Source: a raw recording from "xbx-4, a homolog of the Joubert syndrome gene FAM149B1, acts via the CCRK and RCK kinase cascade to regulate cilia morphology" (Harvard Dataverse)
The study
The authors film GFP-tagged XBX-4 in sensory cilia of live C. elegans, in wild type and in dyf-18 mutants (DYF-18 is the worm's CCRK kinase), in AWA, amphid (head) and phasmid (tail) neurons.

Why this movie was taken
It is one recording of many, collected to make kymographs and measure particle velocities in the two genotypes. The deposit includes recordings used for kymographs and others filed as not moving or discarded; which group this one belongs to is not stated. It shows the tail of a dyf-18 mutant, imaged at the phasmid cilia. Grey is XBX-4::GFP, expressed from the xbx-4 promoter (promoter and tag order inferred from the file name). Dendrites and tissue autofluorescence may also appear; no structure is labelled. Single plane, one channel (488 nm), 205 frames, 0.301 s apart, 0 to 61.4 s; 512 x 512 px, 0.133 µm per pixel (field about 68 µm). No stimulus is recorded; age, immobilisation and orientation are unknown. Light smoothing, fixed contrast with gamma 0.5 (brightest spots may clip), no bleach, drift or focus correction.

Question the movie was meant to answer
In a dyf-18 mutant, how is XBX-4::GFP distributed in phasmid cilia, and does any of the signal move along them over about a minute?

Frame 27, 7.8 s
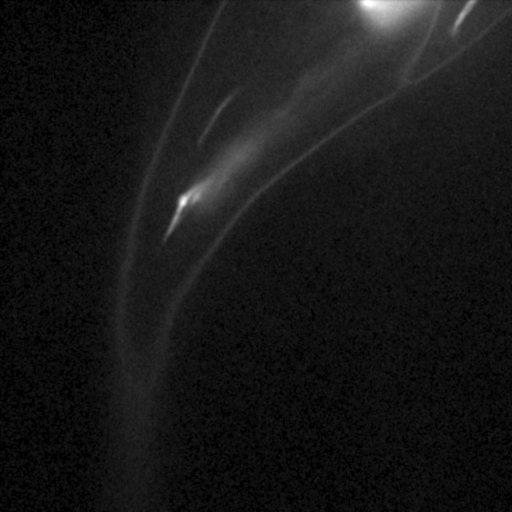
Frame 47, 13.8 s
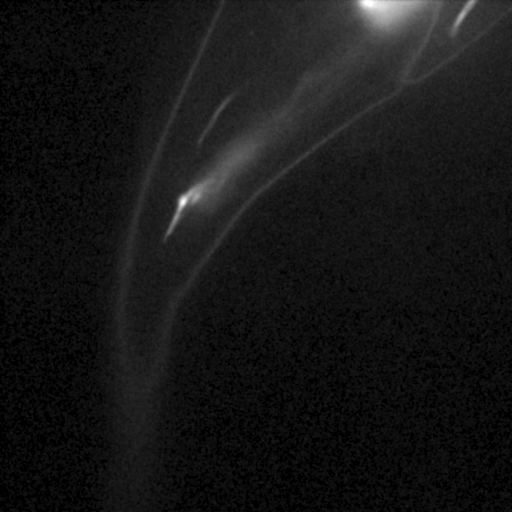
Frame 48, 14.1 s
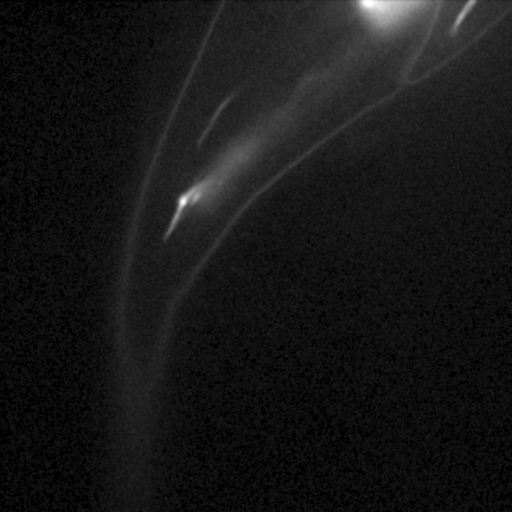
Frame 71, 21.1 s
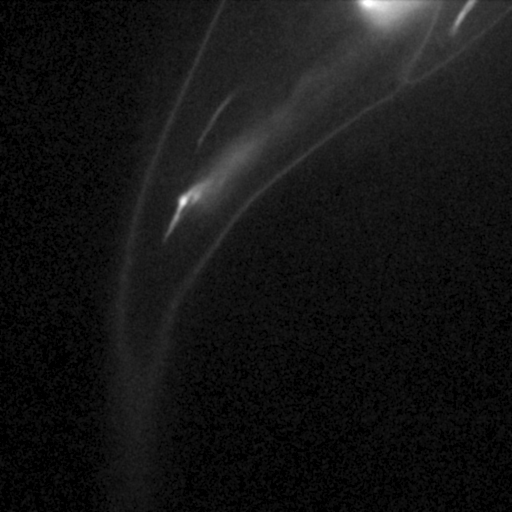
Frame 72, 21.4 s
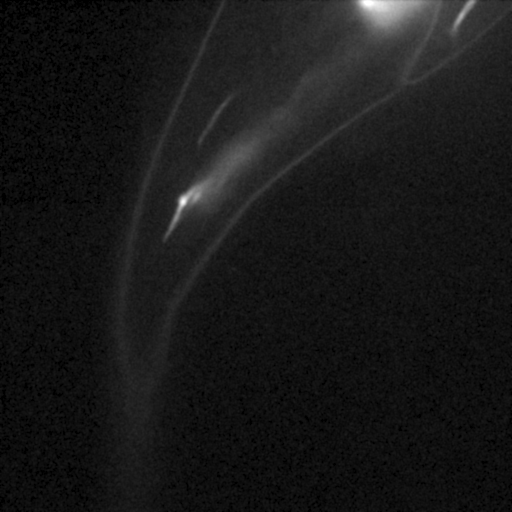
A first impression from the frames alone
XBX-4::GFP moves outward at about 0.3 µm/s in dyf-18, well below the usual IFT range. The notes follow several faint patches (5 to 12% above the local shaft) outward at 0.2 to 0.4 µm/s, before and after the focus shift, while the separate streak and body outline show no such motion. Other studies put IFT at about 0.5 to 1.5 µm/s, and the two wild-type recordings mentioned in the summary gave about 0.6 to 1 µm/s. A uniformly slow outward stream would suggest altered motor engagement without DYF-18, or XBX-4 riding a slow carrier. This is one animal, contrast is low, and two other mutant recordings gave no clear speed, so the genotype effect is a guess.

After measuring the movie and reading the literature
Slow outward cilium traffic in some mutant worms
In tail cilia of 2 of 4 worms lacking the kinase DYF-18, the tagged cilium protein XBX-4 creeps outward at only about 0.15 to 0.35 micrometres per second halfway along the cilium, where 2 of 2 normal worms run at about 0.6 to 1.1, but the other two mutants gave faster or unclear speeds, so the link to the mutation is unproven.

Two limits come first. The slow speed is clear in only 2 of 4 dyf-18 animals (2 of 6 cilia), and no motor or IFT marker was filmed, so the cause is untested.

The first reader saw faint XBX-4::GFP patches creeping outward along a dyf-18 phasmid cilium. In the first 37 s this is real. Drift is sub-pixel, and the kymograph shows oblique bands while base and tip stay still. A speed scan peaks at 0.32 um/s outward (z=8.4), higher than any off-cilium line (up to 7.2). Synthetic 0.3 um/s tracks return as 0.26-0.36, and gamma makes no difference. After the focus step at frame 124 the speed is unstable, so that half is not confirmed.

Is it abnormally slow? Near the base, hardly. Published wild-type kinesin-II moves at 0.1-0.35 um/s across the transition zone before accelerating, and wild-type movie 197 runs at 0.44 in the first 3 um. There the reader's own refuter is met. At 2.4-4.8 um the picture differs: about 0.3-0.36 here against 0.62, 0.70 and 1.14 in three cilia of two wild-type animals, which remain fast when cut to the same length. What stands out is the missing acceleration.

The genotype link is weak. Mutant 167 has an even slower stream in one cilium (0.14-0.18), but 169 is unstable and 179 shows 0.5-1.1. The method also favours slow tracks: fast synthetic ones of equal strength gave far lower scores, so a fast stream could be hidden in this noise. I withdraw any claim about missing inward traffic, because sub-windows exceed threshold.

The leading reading, inferred, is that XBX-4 rides IFT trains whose kinesin-2 motors are slowed without DYF-18. A short cilium, animal condition and detection bias together are about as likely.

Even if right, it is of a known kind: by their titles, Burghoorn 2007 and Yi 2018 report DYF-5 and CCRK effects on kinesin-2 motility. The record says the authors quantified XBX-4::GFP velocities in both genotypes; their paper was unreadable. Left over is only that XBX-4 itself stays slow past the base in 2 of 4 mutants. Position-resolved speeds in many animals with an OSM-3 or IFT-B marker would settle it.

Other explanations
1. Position and length: IFT is normally slow near the base, and this cilium is short (about 5.8 um against 7-9 um, by eye). For: wild-type 197 at 0.40-0.44 within 0.8-3.2 um; PMC11043347 gives kinesin-II 0.1-0.35 um/s across the transition zone. Against: 0 of 3 wild-type cilia remain slow at 2.4-4.8 um. About 20%.
2. Animal condition (temperature, anaesthetic, light, health) independent of genotype. For: 2 of 4 mutants are not clearly slow, conditions unrecorded. Against: a second mutant is slow too. About 22%.
3. Detection bias: slow tracks are easier to see. For: synthetic tracks of equal strength gave z 6-10 at 0.3 um/s but only 1-5 at 0.5-1.1, so a fast XBX-4 stream could coexist unseen. Against: fast streams were found in wild type with z 5-15. About 10%.
4. XBX-4 on a slow carrier separate from IFT: untestable without a second channel. About 5%.
5. Drift, focus, compression or display artefact. Against: sub-pixel drift, static base and tip, same speed with and without gamma. About 3% for frames 1-122; not excluded for 126-205.

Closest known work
Nearest paper opened: PMC11043347 (passages). Wild-type C. elegans kinesin-II speeds up from about 100 to 350 nm/s across the transition zone and substantially after about 1 um. Same: slow base speed. Left over: in 2 of 4 dyf-18 animals the slow speed continues well past that zone, for XBX-4.
Nearest in subject, not readable: Yi et al. 2018, Traffic (title only), MAK and CCRK kinases regulate kinesin-2 motility in C. elegans cilia; CCRK is DYF-18. Burghoorn et al. 2007, PMC1855366 (tried; title), DYF-5 mutation reduces kinesin-2 speed; same pathway, other gene and cargo. Maurya & Sengupta 2021, PMC8692433 (tried), same movies.
Also tried and not readable: PMC9407615.
Opened, more distant: PMC9391949 (DYF-18 upstream of DYF-5, loss elongates cilia, no velocities in the passages), PMC3555793 (IMCD3 cells, IFT about 0.4 um/s), PMC11217292 (dyf-5 suppresses hyperactive OSM-3), PMC11412320 (mouse Ccrk-Mak/Ick), PMC13126320 (xbx-4 behaviour), PMC11593760 (no match), PMC10281263 (cites the source paper only).

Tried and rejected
Pairwise cross-correlation at 1.06 um separation: underpowered; not used, its failures are listed under details.
First speed scan: undefined on short segments; replaced in a check.
2-um windows: often ran to the fast limit of the scan, in wild type too (wild-type 194 near the base gives 1.58, the limit).
Claim that inward traffic is missing: dropped. Over the whole shaft inward z is 2.2, but sub-windows give inward z 3.3-4.7, above threshold, and a wild-type kymograph added to the main one was mostly not recovered as inward motion.
Merged second shaft: not an independent repeat.
Processing: 0.8 px smoothing and my own light time smoothing are far smaller than a 2-3 um track and cannot create one direction of travel; gamma makes no difference (0.30 against 0.32); base saturation lies outside the measured window. Movie 167 averages 3 raw frames and is author-aligned, as are 169, 179 and wild-type 194; wild-type 197 and this movie are unaligned. Cutting wild type to 122 frames leaves it fast, 0.66-1.06.

